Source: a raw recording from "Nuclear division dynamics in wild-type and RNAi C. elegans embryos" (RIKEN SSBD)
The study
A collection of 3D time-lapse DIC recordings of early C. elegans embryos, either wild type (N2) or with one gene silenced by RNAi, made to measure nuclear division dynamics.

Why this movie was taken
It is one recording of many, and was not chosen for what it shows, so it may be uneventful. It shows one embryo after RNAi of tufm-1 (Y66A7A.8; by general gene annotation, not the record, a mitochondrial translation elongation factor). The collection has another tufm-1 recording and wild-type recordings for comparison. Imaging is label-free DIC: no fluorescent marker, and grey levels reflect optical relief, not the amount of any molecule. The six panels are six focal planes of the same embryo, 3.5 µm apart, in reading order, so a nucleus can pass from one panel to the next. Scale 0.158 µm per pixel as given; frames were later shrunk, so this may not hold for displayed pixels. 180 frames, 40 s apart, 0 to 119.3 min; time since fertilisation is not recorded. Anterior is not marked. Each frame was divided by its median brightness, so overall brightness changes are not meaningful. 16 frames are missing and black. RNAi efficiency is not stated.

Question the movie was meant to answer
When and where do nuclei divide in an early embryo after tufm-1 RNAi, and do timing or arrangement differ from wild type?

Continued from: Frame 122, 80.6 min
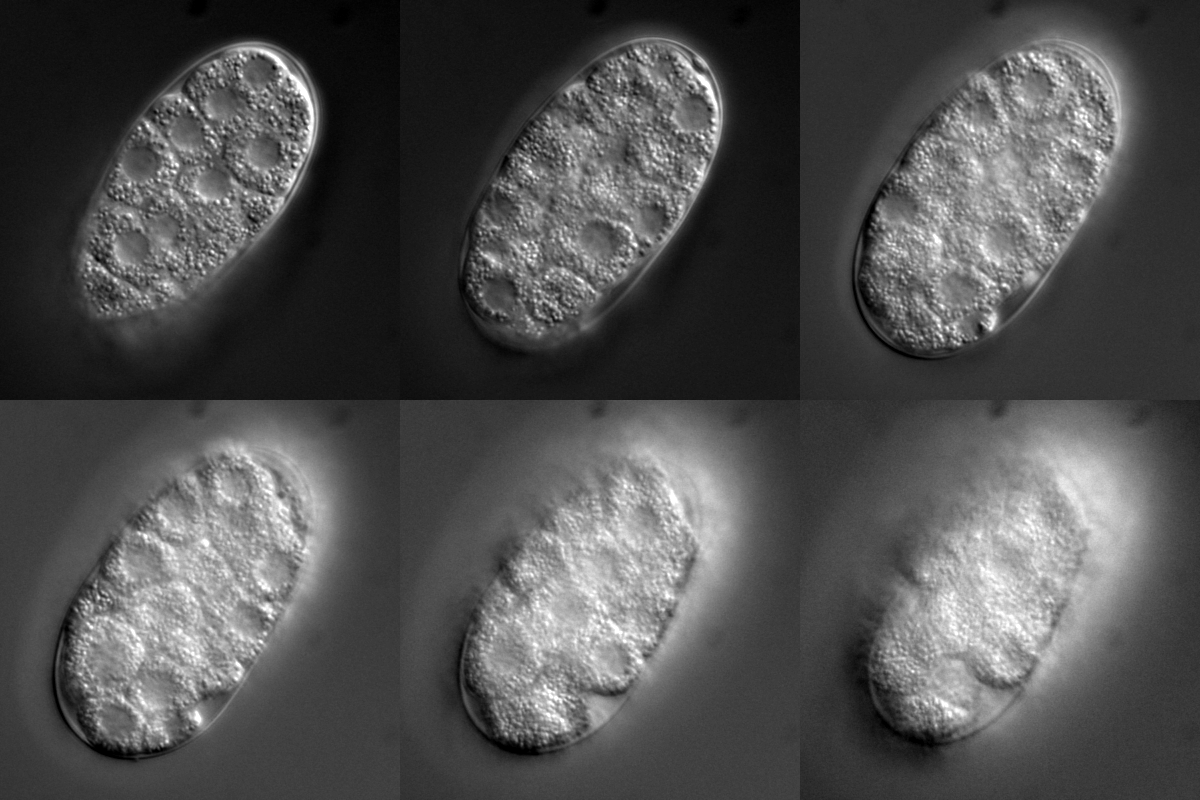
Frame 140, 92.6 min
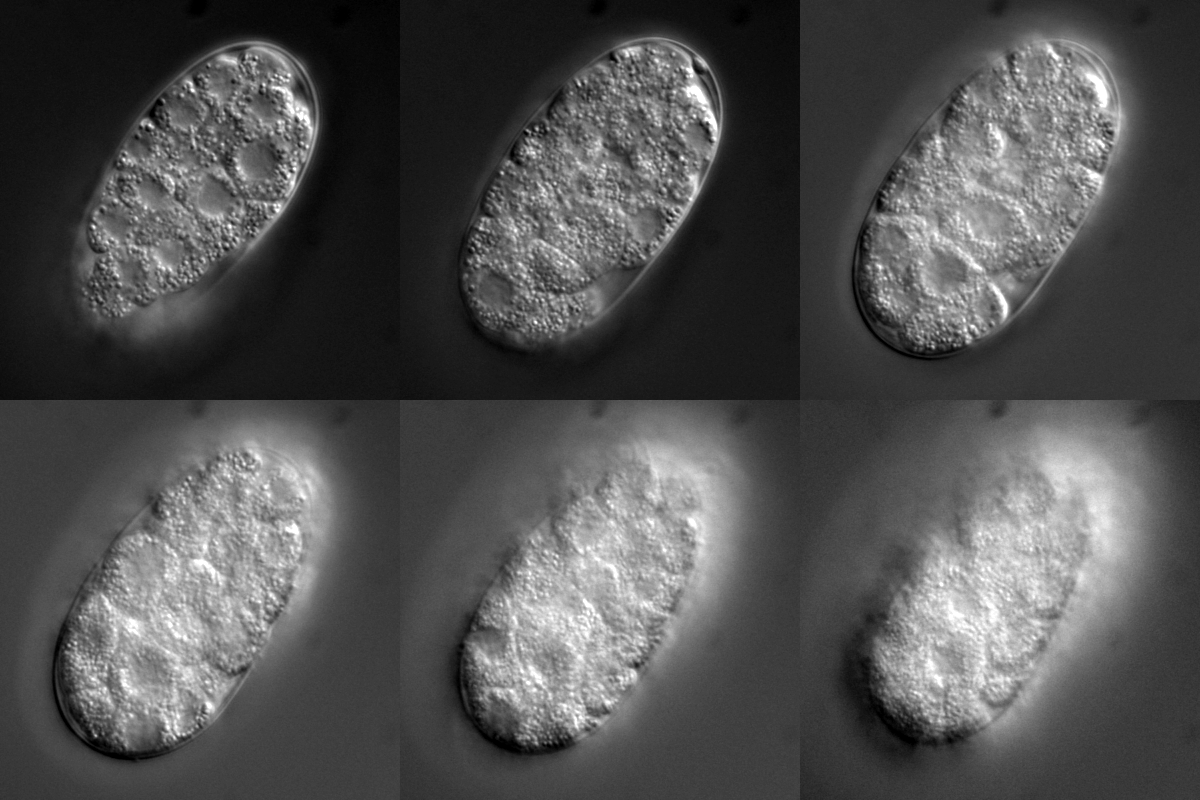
The embryo carries its AB descendants through another mitotic round while its probable endoderm precursors finish moving inside. The Ea nucleus can be followed in the same focal plane from about 10 µm below the ventral surface at 80.6 min to about 12 µm at 92.6, and Ep's from about 9 to 13 µm, close to the midline. Ep's cell narrows toward the ventral gap, as a constricting outer surface would make it. In wild type these cells internalise by apical constriction while neighbours close over them [PMC10081768]; here the gap fills in the deeper planes yet widens in the upper ones, so covering looks incomplete. Ea and Ep keep large, bounded nuclei throughout, fitting their slow cycle.

Most AB nuclei remain round until about 88.6 min. By 90.6 many in the second plane lose their outlines, and at 92.6 that plane is mostly granule-filled, while the top plane holds smaller nuclei. Breakdown near 89–91 min is about 26–28 min after the last wave, against about 17 min before that. Such lengthening is normal as cells shrink, and three wild-type recordings from this collection show about 24–28 min between the corresponding collapses in nuclear area, so it is not evidence of an RNAi delay.

A large deep posterior nucleus, probably a C daughter's, is lost between 80.6 and 82.6 min, about 25 min after C's. Two large nuclei persist in the middle of the top plane, so timing still differs between lineages.

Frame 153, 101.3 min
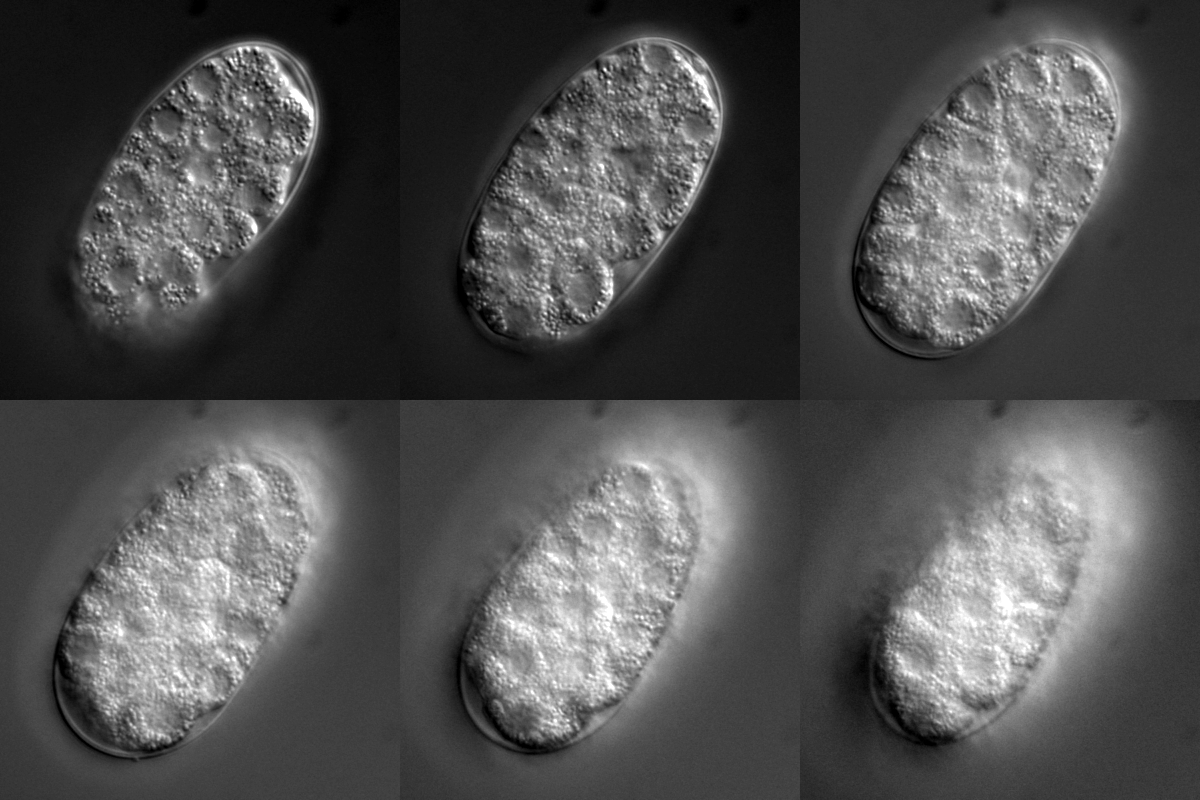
The AB descendants are probably leaving their mitotic round and returning to interphase as smaller cells, while the internalised endoderm precursors enter mitosis. The second plane, almost without nuclear outlines at 92.6 min, shows new anterior nuclei by 101.3, and several small, bounded ones appear anteriorly in the third plane from about 97–98 min. This supports the proposed 89–91 min breakdown, although a reliable count is not possible.

The probable Ea nucleus fades around 94–96 min and Ep's around 96–97 min, both deep inside the posterior half. That is about 41–43 min after E's breakdown, far longer than any earlier cycle here. In wild type the E daughters are the first cells with a gap phase [PMC4309120], which would explain the pause, during which they moved inward. No furrow was followed. The two large upper nuclei persist to about 95.3 min and are gone by 97.3; if they are MS granddaughters, that is about 24 min after MSa and MSp.

A posterior flank cell appears to shift from the third plane into the second, where by 101.3 min it bulges into the ventral gap with a large, bounded nucleus; its identity is not secure. A fluid space opens at the posterior pole from about 97 min. Packing forces and some rolling probably contribute, and neither indicates an RNAi defect.

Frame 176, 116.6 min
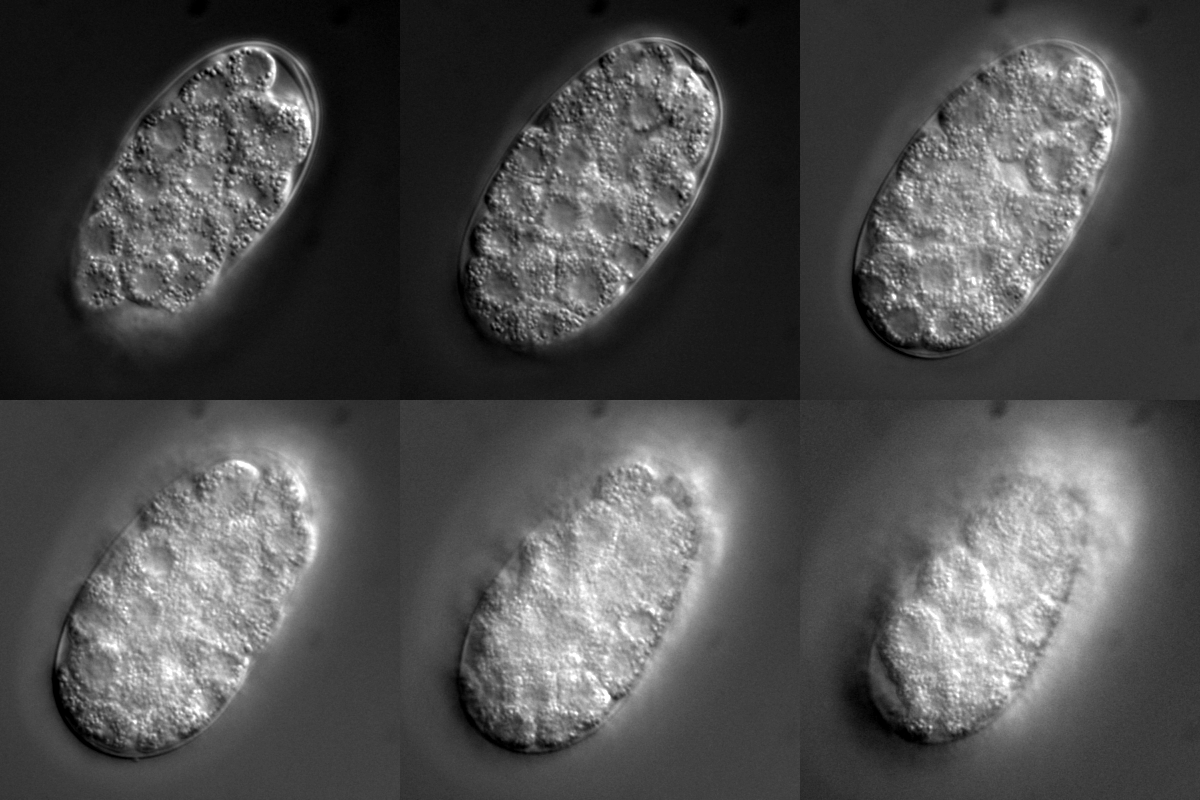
The AB descendants are mostly back in interphase, and the embryo is repacking as slower cells probably divide. Many round, bounded nuclei fill the second plane by 109–111 min and persist at 116.6, about 26 min after the proposed AB breakdown. With no synchronous loss of outlines, this cycle already nearly matches the previous 26–28 min interval. Lengthening is normal at this age, so it does not reveal an RNAi delay.

The posterior flank cell still bulges at 104.0 min, but it is less distinct by 109.3 and the gap is largely closed by 111.3. Neighbours probably spread over or against it through adhesion and actomyosin tension, although division or rolling could contribute; ingression is not shown. A cleft opens between deep posterior cells at 111.3 min and rounded lobes occupy that region at 114.0, consistent with late mitoses there, but no furrow can be followed.

From 114.0 min a notch sets off a rounded anterior cell while the posterior fluid space shrinks, so the embryo's packing, or its position in the shell, shifts posteriorly.

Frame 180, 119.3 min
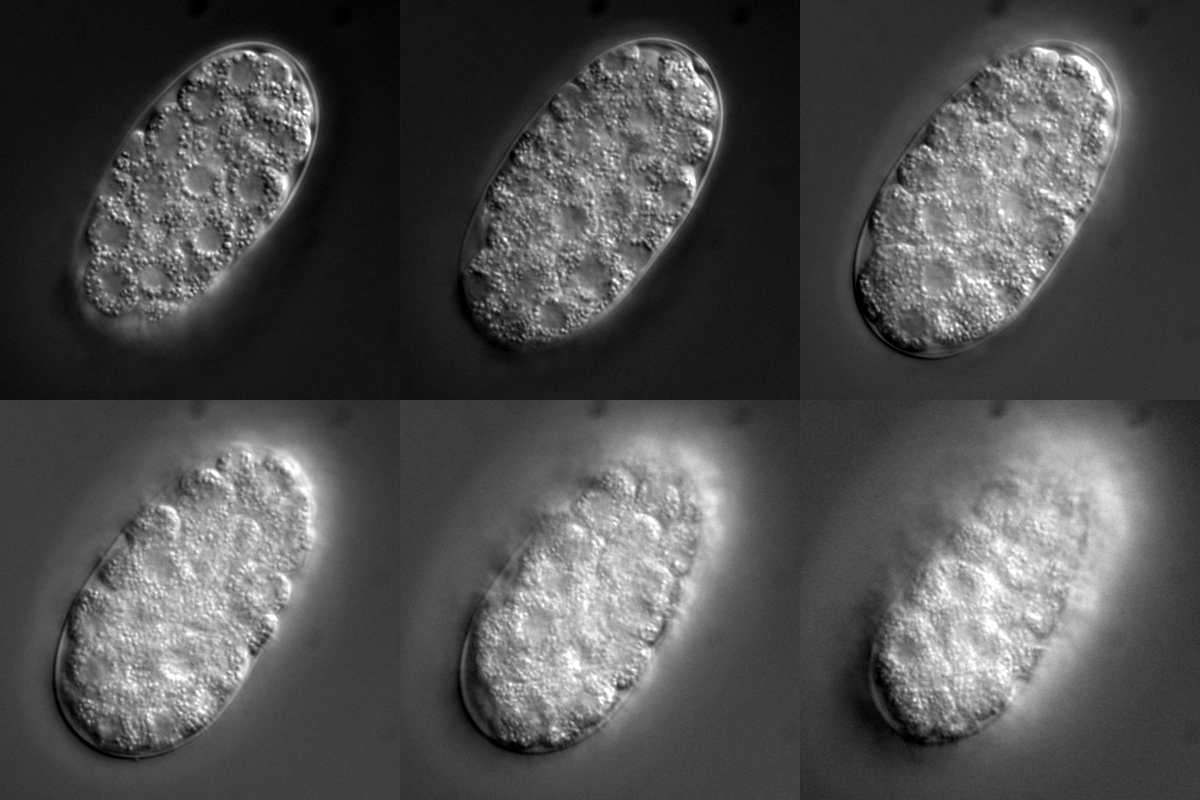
The embryo is probably starting another mitotic wave as the recording ends. Cells along both flanks round up in the deeper planes, with notches appearing between them from 118.0 min and deepening by 119.3, as expected when actomyosin cortical tension rises in mitosis. Several nuclei also blur in the second plane, and a large anterior nucleus in the third is sharp at 117.3 min, faint at 118.0 and gone by 119.3. If these are AB descendants, breakdown near 118–119 min would come about 28 min after the last wave. Most top-plane nuclei stay round and bounded, so entry is staggered, although cell rearrangement or rolling could explain some losses. No furrow is complete.

The anterior notch closes by 119.3 min as its cell, nucleus still bounded, settles against its neighbours. That argues that its rounding was packing rather than division.

Over two hours, this RNAi blocks neither the early asymmetric divisions nor repeated cleavage. Knockdown may be weak or maternal mitochondria may buffer it; any delay requires wild-type timing.

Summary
The embryo cleaves without growing, dividing a polarised egg into smaller cells whose lineages keep different cell-cycle clocks. At 0.0 min the pronuclei are migrating under a deep pseudocleavage furrow; by 1.3 min they have met and the furrow has relaxed, and by 2.7–3.3 min the pair has centred and turned. The zygote enters mitosis around 3.3–4.7 min and cleaves unequally from 6.7 min into AB and P1, as expected when PAR polarity displaces the spindle. AB loses its nuclear envelope around 17 min and P1 around 19 min, giving four cells by 22–24 min. ABa and ABp follow at 30–31, EMS near 35 and P2 near 39 min; P2 cuts off a small presumptive P3 by 41.3 min.

AB descendants then enter mitosis near 46, 62–64, 89–91 and probably 117–119 min. MS (about 51), E (53–54) and C (57) fall between the first two of these waves; P3 follows at about 64 min and divides unequally, and MSa and MSp at about 72. From about 75 min the probable Ea and Ep move inward behind a ventral gap, and they enter mitosis only around 95–97 min. Between divisions nuclei swell and contacts flatten, probably as cortical tension falls and adhesion dominates. Spindle elongation and shell confinement probably drive much of the repacking.

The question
Largely, for this one embryo. The movie gives division order and approximate times to about 24 cells, and geometry most securely to eight. Fading nuclei and furrows at 3.3–8.0, 17.3–22.0, 30.7–41.3, 46.0–57.3 and 64–74 min are the main evidence. AB leads P1, EMS leads P2, and P0, P2 and P3 divide unequally, all matching the known wild-type pattern. Successive AB intervals are roughly 13, 13, 15, 17, 27 and 28 min, the last two least certain. A wild-type recording from the collection, read the same way, gives about 15, 14, 16 and 18–19 min, then about 25 min, and its EMS and P2 lags are also about 4 min each. Two further wild types and the second tufm-1 recording show about 23–28 min between the waves seen here near 64 and 90 min. So no arrest, misplacement or slowing is apparent. A change of a few percent cannot be excluded, because temperature is not recorded and frames are 40 s apart. Deep blur and crowding prevent tracking every cell after about 60 min, and unknown RNAi efficiency means normal divisions do not show that TUFM-1 is dispensable.

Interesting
1. The AB cycle lengthens abruptly, from about 17 to 26–28 min after the 62–64 min wave, but wild-type embryos do much the same. This looks like the normal programme, in which the intermitotic phase lengthens as cells shrink [PMC4309120], rather than failing mitochondrial supply. Confidence is fairly high that any RNAi effect is small, and low for the cause. Histone-labelled lineaging of many embryos at one temperature, with ATP sensors and a knockdown check, would test it.

2. P2 slides dorsally beside EMS by 30.0 min, then returns to the posterior pole by 34.0 min as ABp elongates, while keeping its EMS contact. Neighbours' spindles may reposition a signalling cell. I am fairly sure of the shift, but some could be rolling. Membrane markers, shell landmarks and blocking ABp elongation would separate these.

3. The probable Ea nucleus moves from about 7 µm below the ventral surface at 68–72 min to about 12 µm at 92.6, and Ep's from about 8 to 13 µm, while a ventral gap opens just after MSa and MSp divide. That matches the wild-type start of gastrulation [PMC10081768] and suggests that the actomyosin work of ingression survives this RNAi. Confidence is moderate; rolling could add to the shift. An endodermal reporter with membrane and myosin markers would decide.

